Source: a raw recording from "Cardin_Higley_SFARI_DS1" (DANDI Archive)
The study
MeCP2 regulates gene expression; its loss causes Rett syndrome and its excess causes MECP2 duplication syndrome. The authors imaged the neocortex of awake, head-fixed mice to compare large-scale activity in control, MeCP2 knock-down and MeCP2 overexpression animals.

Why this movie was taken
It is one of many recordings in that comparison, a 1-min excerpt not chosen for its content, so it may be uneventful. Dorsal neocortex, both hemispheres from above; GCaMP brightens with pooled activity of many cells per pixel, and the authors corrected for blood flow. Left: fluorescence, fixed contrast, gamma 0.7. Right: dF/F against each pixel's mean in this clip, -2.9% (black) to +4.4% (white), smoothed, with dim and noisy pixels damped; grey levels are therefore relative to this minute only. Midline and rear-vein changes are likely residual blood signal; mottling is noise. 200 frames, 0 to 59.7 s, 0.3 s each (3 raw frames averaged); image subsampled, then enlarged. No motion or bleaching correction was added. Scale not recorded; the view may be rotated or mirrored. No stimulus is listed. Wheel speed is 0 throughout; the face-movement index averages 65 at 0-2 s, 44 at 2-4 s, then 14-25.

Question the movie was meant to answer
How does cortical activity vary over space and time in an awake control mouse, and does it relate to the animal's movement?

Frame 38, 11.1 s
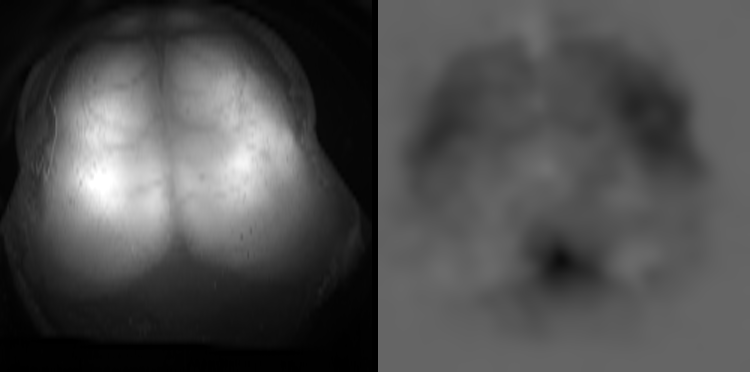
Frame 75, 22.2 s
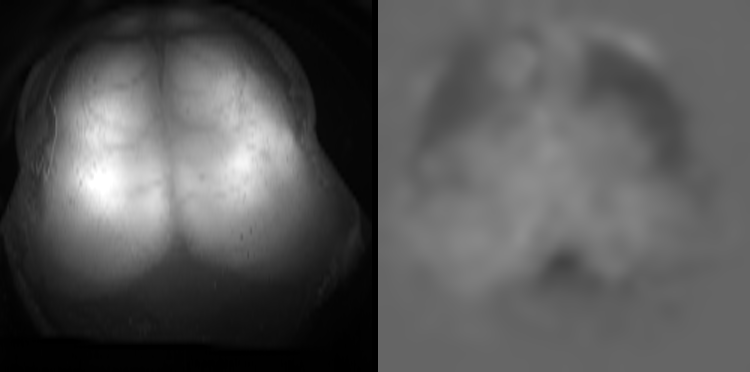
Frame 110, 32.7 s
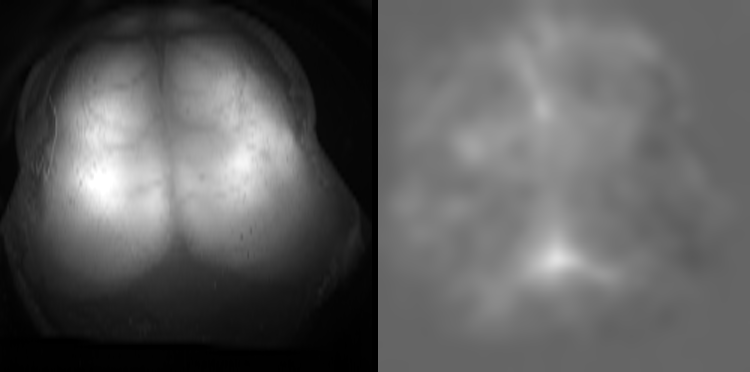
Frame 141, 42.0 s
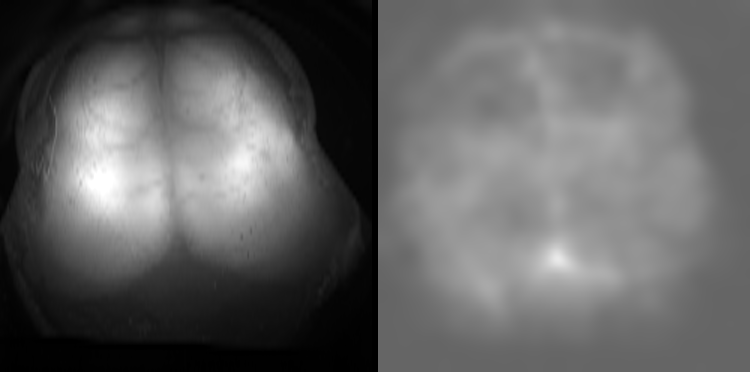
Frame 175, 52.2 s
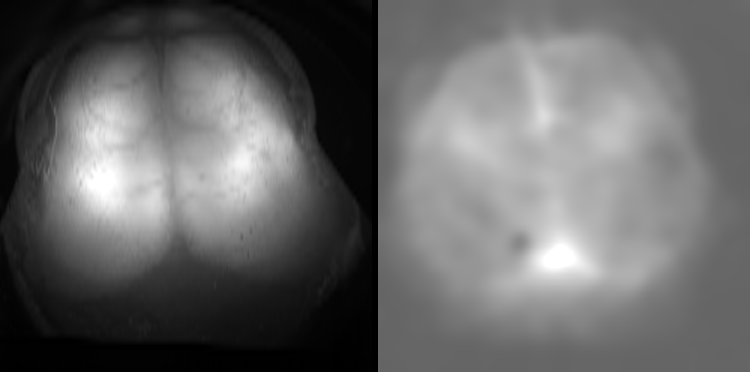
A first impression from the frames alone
The anterolateral territory acts as one module whose sign relative to the rest of cortex flips from low to high mid-recording. Seen: a mirrored anterolateral crescent is lower than medial and posterior cortex at 6.6, 8.4, 11.1 and 22.2 s, with a rather sharp edge at 22.2 s. A similar territory is higher than the rest at 27.0, 35.7, 44.1 and 47.7 s. The notes call the deficit a passing state but do not link it to the later excess. Inference: this could be one functional network, perhaps orofacial sensorimotor and lateral motor cortex, quiet after the face calms and re-engaging later under another internal state. A middle cerebral artery territory with its own vascular tone could give a similar shape.

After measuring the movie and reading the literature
Front-side cortex flickers both ways at rest
In one motionless awake mouse, matching patches at the front and sides of both brain hemispheres repeatedly brightened or dimmed relative to the rest of the cortex for about a second at a time, on top of a small slow shift of unknown cause from lower to higher after about 24 seconds.

What failed first. I had argued that 18 strong reversals refute a mid-recording switch. That count depends on the comparison region: 7 to 23 over five choices. The slow shift is also firmer than I first said. And the test that the fast events themselves change polarity is not significant (p = 0.06-0.58). 

What is seen. At 8 of 8 named times both anterolateral crescents differ from the rest in the direction the first reader gave, with the same signs for 5 of 5 comparison regions. A left seed picks out the right crescent in both halves without choosing frames. Most of the time the crescents follow the rest of cortex (r = 0.80); the crescent pattern is a departure from a shared signal. Left-right coupling alone is not special to this site, but its looser tie to the rest is, in 6 of 6 movies. 

The departures are short. The contrast loses most of its memory by 0.6 s and changes sign 59 to 69 times, and lows recur at 30.3, 35.1 and 50.1 s within or just after the supposed high epoch. So there is no sustained flip of sign. There is a shift in balance: strong lows outnumber highs 15-19 to 1-2 before 24 s, and highs outnumber lows afterwards, in 5 of 5 references (corrected p up to 0.042; up to 0.067 with shifted ROIs). An offset of about 0.5 points under unchanged flicker explains this. After 50 s the balance depends on the reference. 

Could the processing make it? The left fluorescence panel shows the same contrast (r = 0.995), and shift and zoom are negligible. The clip-mean reference makes 'sign' relative, the one-minute excerpt holds a single shift, sparse stills hide the fast changes, and averaging three frames at 10 Hz leaves aliased heartbeat untested. No drift correction was made, so drift or slow blood signal could produce the offset. 

Other movies. In 4 of 4 with both states the crescents are relatively higher, more left-right coupled and less tied to posterior cortex in stillness than in running, though one has only 20 still frames. The clear map appears in 3 of 5; expected higher absolute variance at rest appears in 2 of 4. 

This fits Shahsavarani and colleagues, PMC10592480, who report strong, bilateral anterior lateral frontal fluctuations decoupled from posterior cortex in quiet rest. Left as new is one slow offset in one mouse, with facial movement as a post hoc correlate (r = -0.52 to -0.70 after 4 s; -0.19 with the start included). Neural origin, area identity and cause are untested.

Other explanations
1) One sustained sign flip (first reader). For: strong lows precede and strong highs follow about 24 s, 5 of 5 references. Against: 59-69 sign changes, 7-23 strong reversals, lows at 30.3, 35.1 and 50.1 s in all 5 references, and low/high after 50 s depends on reference. As a change of offset, supported; as a switched sign state, about 0.1. 
2) Blood or arterial territory. The fast part is unlikely: it changes faster than the roughly 0.5 Hz cut-off for blood signals in PMC10592480, and regressing vein and rest signals leaves r = 0.91. The slow offset lies inside the blood band and is not protected by this argument; slow contrast against slow vein r = 0.18. About 0.1 for fast, 0.35 for slow. 
3) Drift or bleaching for the slow offset: no correction was made; about 0.25. 
4) Motion or focus: shift and zoom far too small; the sharpness correlation of 0.34 is probably because activity changes the image texture, but that is inference. About 0.03. 
5) Any mirrored pair behaves so: bilateral coupling is not specific (hindlimb-like 0.70 and posterior 0.65 against crescent 0.51 here). What stands out is the lower tie to the rest, 0.80 against 0.92-0.97. 
6) Posterior cortex moves instead: contrast against rest r = -0.40, but the residual still goes from -1.23 at 6.6 s to +1.27 at 35.7 s.

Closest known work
PMC10592480 (Shahsavarani 2023, opened) is the nearest. SAME: awake mice at rest; anterior lateral frontal cortex varies strongly at about 0.1-6 Hz, is more bilaterally symmetric and less synchronised with posterior cortex than in locomotion; sustained rest has lower arousal, and mice move in and out of two rest states. The text points to Figs 4-6. DIFFERS: they report variance and correlation, not the direction of departure, in the passages I read; red-shifted indicator; pupil and blood measured. What is left as new: only the slow low-to-high offset within rest, whose cause is untested. 
PMC5328594 (Xiao 2017, passages) and PMC10645427 (passages): spontaneous or spike-linked cortical motifs; no such offset found. 
PMC6510533 and PMC9671502: abstracts only. 
Vanni 2017 on cycling between macroscale modules is recalled, not found; a lead, not a test.

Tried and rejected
ROI script failed on syntax, rerun as a check. Early/late map correlation of -0.66 is partly circular. First-half against second-half mean: not significant, p = 0.10. The p = 0.000 for 24-48 s used a hand-picked window; replaced. Mouse 101's face correlation used placeholder values; discarded. Higher crescent variance in stillness, expected from PMC10592480, is not consistent: 0.56 against 0.55, 0.64 against 0.55, 0.37 against 0.47, 0.41 against 0.47; relative to the rest it is higher in 4 of 4 (ratios 0.80/0.75, 1.31/0.82, 0.91/0.88, 0.92/0.82), in part by small margins. Largest contrast at the crescent fails in 2 of 6 movies. First draft's 18 reversals is one of five reference choices.

